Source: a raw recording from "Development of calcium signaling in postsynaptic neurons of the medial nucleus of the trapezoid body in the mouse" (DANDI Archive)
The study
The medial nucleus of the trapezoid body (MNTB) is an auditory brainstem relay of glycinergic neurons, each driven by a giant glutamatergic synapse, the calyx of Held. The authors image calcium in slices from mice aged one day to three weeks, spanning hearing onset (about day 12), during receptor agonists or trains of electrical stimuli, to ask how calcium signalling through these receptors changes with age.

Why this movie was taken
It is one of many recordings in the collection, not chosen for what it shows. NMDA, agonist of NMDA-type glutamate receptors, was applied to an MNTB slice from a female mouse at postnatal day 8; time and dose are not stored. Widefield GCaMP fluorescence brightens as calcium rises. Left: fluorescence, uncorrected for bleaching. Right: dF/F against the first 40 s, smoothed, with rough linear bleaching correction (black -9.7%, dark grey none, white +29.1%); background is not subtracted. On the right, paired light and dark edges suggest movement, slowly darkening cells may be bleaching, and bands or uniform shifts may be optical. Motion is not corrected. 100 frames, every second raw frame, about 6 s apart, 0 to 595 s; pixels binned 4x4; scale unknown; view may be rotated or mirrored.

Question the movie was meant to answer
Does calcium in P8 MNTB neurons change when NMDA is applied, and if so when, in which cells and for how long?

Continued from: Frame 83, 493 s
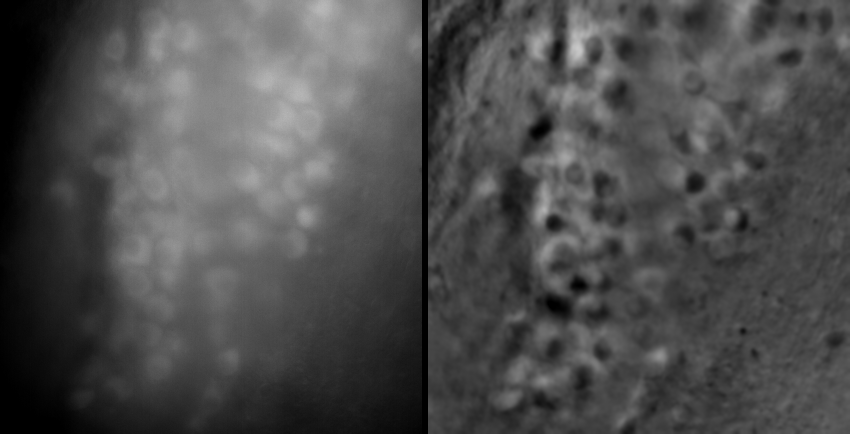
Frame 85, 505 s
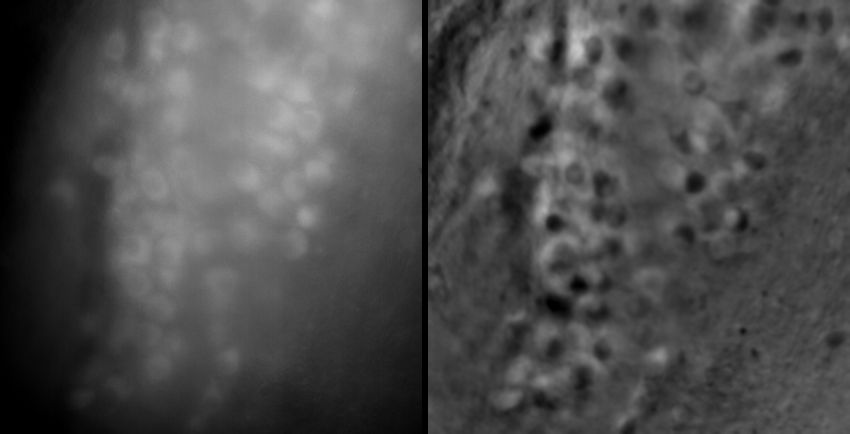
The MNTB neurons show no calcium change over these 12 s: no soma in either column starts a rise or drops, and the rims, dark centres and the bright lone cell below the columns all stay as they were. The top and bottom of the field dim at 499 s and recover by 505 s while the middle holds steady, across cells and cell-poor tissue together, so this is optical rather than a brief calcium dip.

More than five minutes after the collective rise began, the neurons are therefore steady at a level these images cannot separate from rest. The unchanging rims add a little support for a lasting shift in position, focus or cell shape over calcium still being cleared. Steady fluorescence does not show that the membrane is back at rest, since desensitised NMDA receptors, inactivated calcium channels or completed washout could all leave the cells this quiet.

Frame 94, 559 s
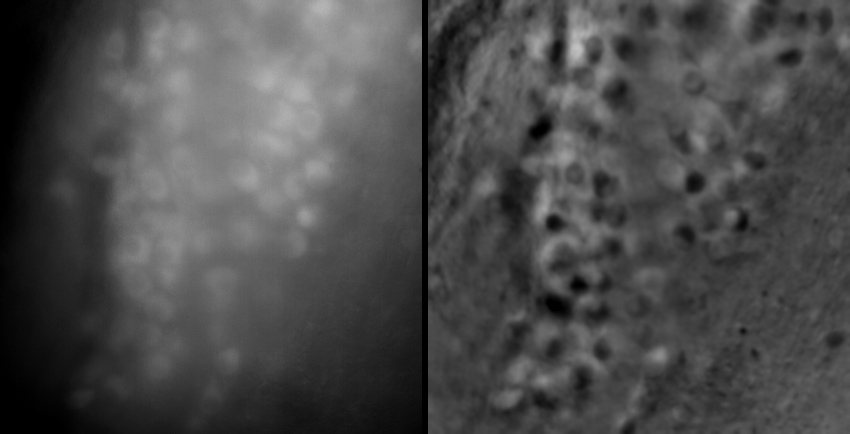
The MNTB neurons remain quiet through 559 s, 391 s after the collective rise began: no soma in either column starts a calcium rise or drops abruptly. The field dims very slightly, with the tissue between the columns fading along with the cells, so bleaching or optical drift explains this more simply than continued extrusion.

The rims, dark centres and paired edges stay in place, including the dark inner soma of the right-hand column and the curved rim low in the left-hand column. Whatever moved or reshaped these cells has therefore not reversed. If NMDA-driven swelling contributed, the neurons have not visibly recovered from it, but a lasting slice shift or focus change would look the same.

The clear calcium response was thus transient, with a rise over tens of seconds, a peak held for only about 20 s, a fall to half within about 45 s and a tail over minutes. Its exact end is hidden by drift and bleaching, and the lasting quiet still cannot separate washout from desensitised receptors.

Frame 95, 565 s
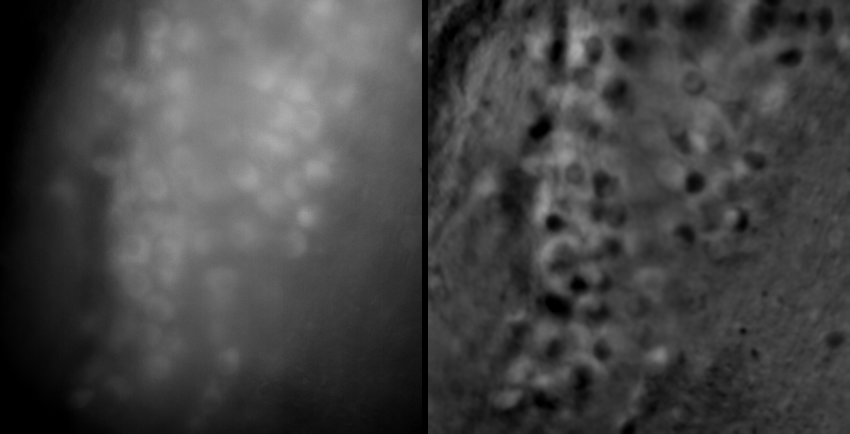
The MNTB neurons show no calcium change over these 6 s. No soma in either column starts a rise or drops, and the rims, dark centres and bright lone cell below the columns keep their places and strengths. The top and bottom of the field dim, but the middle does not and cells and cell-poor tissue change together, so this is no more than the optical flicker seen before.

Almost 400 s after the collective rise began, the neurons thus remain steady, with no sign of a second calcium load or of the delayed, sustained rise that can follow severe glutamate overload in other neurons (PMC9313431). That argues mildly against widespread calcium dysregulation here, but cannot exclude injury: the dark centres and displaced edges persist, and steady GCaMP fluorescence shows neither membrane potential nor whether the cells could respond to NMDA again.

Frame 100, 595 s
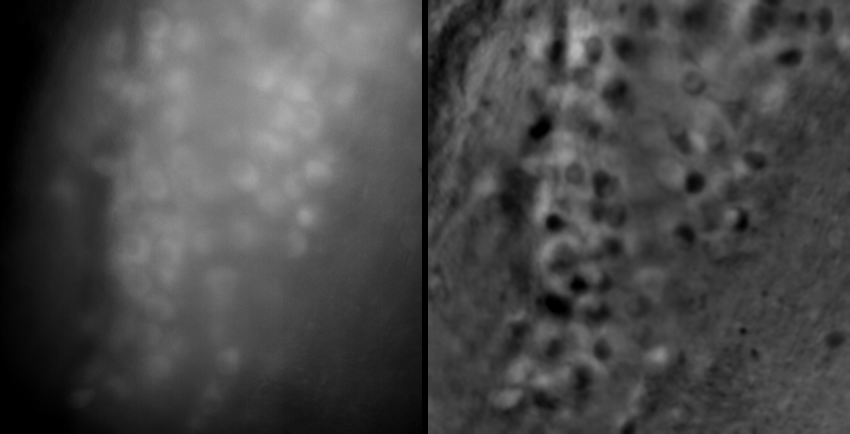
The MNTB neurons end the recording without visible calcium change: over these last 30 s no soma in either column starts a rise or drops, and the rims and dark centres stay fixed. Any slight dimming is shared with cell-poor tissue, so it is probably optical or bleaching.

This movie therefore shows one collective calcium response. It begins near 168 s in both columns, strongest in the middle of the left-hand one and slower in parts of the right, peaks at 192–198 s, falls to half by about 240 s and fades over minutes. NMDA receptor entry, probably amplified by voltage-gated channels, remains the best explanation, but without an application time or receptor block the link is inferred. Whether the local event at 156 s was an early drug response or spontaneous activity is unresolved, although a diffuse brightening starting in the same frame makes drug arrival then plausible.

The 565 s argument against calcium dysregulation was too generous, because damaged neurons leaking GCaMP could also look dark and steady.

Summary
P8 MNTB neurons carry NMDA receptors that bath agonist can open without calyx release. Calcium then reflects entry through receptors and voltage-gated channels, perhaps store release, set against extrusion and buffering.

At rest, activity was sparse: an edge neuron returned to near baseline by 12 s, and another peaked at 78–90 s. By 156 s about eight neighbours at the lower end of the left-hand column had loaded together, and most were clearing by 162 s; a diffuse brightening also began beyond the right-hand column at 156 s and swept across the field. From 168 s calcium rose in both columns, clearly by 174 s, with parts of the right-hand column catching up by 180–186 s. Somata peaked at 192–198 s, roughly 16–40% above their start, without a long plateau, fell to half by about 240 s and to about 30% by 282 s, then tailed off, with no abrupt recovery or second collective rise.

Sustained NMDA is the best explanation of the rise. Desensitisation, channel inactivation or washout could all underlie the decline. By 415 s displaced, defocused or altered somata obscured residual calcium, and the pattern barely changed through 595 s.

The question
Mostly answered. Calcium clearly rises in most visible MNTB neurons of both columns and the cluster beyond the right-hand one, from about 168 s, shown at 174–186 s. The middle of the left-hand column is strong and early, and some right-hand cells are late or weak. The typical soma keeps over half its peak at 234 s and about 15% at 337 s; the end cannot be timed because drift, focus change and bleaching dominate by 415–595 s. Dark cells cannot be counted as non-responders. No application time is stored, but field fluorescence also starts to rise at about 148–162 s in the same mouse given AMPA, in two other P8 mice given NMDA and in a P7 NMDA run, while a P21 NMDA recording shows no comparable sharp rise. That shared timing supports scheduled drug arrival near 150–160 s; without receptor block or a vehicle record, NMDA as the cause here remains inferred. The 156 s event falls in this window, so an early drug response is somewhat more likely than spontaneous activity.

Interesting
1. A local group loaded and largely cleared just before the population rise. The isolated soma in it is probably the edge neuron bright at 0 s, judging by its position, and it began to climb ahead of the others. This could be an unusually excitable group meeting the first NMDA, or spontaneous activity (sure of the event, unsure of cause). Test with long baselines, timed perfusion, tetrodotoxin and an NMDA receptor antagonist.

2. Neurons differed in rise and decline: mid-left cells led, some right-hand cells lagged, and one outer right-hand soma stayed high longest. The right-hand lag is curious because the diffuse brightening began on that side, so drug access alone may not explain it; receptor number, buffering or position along the frequency map could (fairly sure of the difference, unsure of cause). Test by reversing perfusion, using local NMDA puffs and recording from fast and slow cells.

3. Many somata ended with dark centres, paired edges or changed outlines that did not reverse. Most somata shifted by only a fraction of their width, and the shift began before any response; it quickened during the rise and decline at the lower left and had largely stopped by 282 s. Slice drift and focus change are the simplest explanation, with swelling or injury with indicator loss possible (sure of the change, low confidence in swelling). Test with focus-corrected volumes, a calcium-insensitive fill, a death marker, vehicle controls and a second NMDA application.

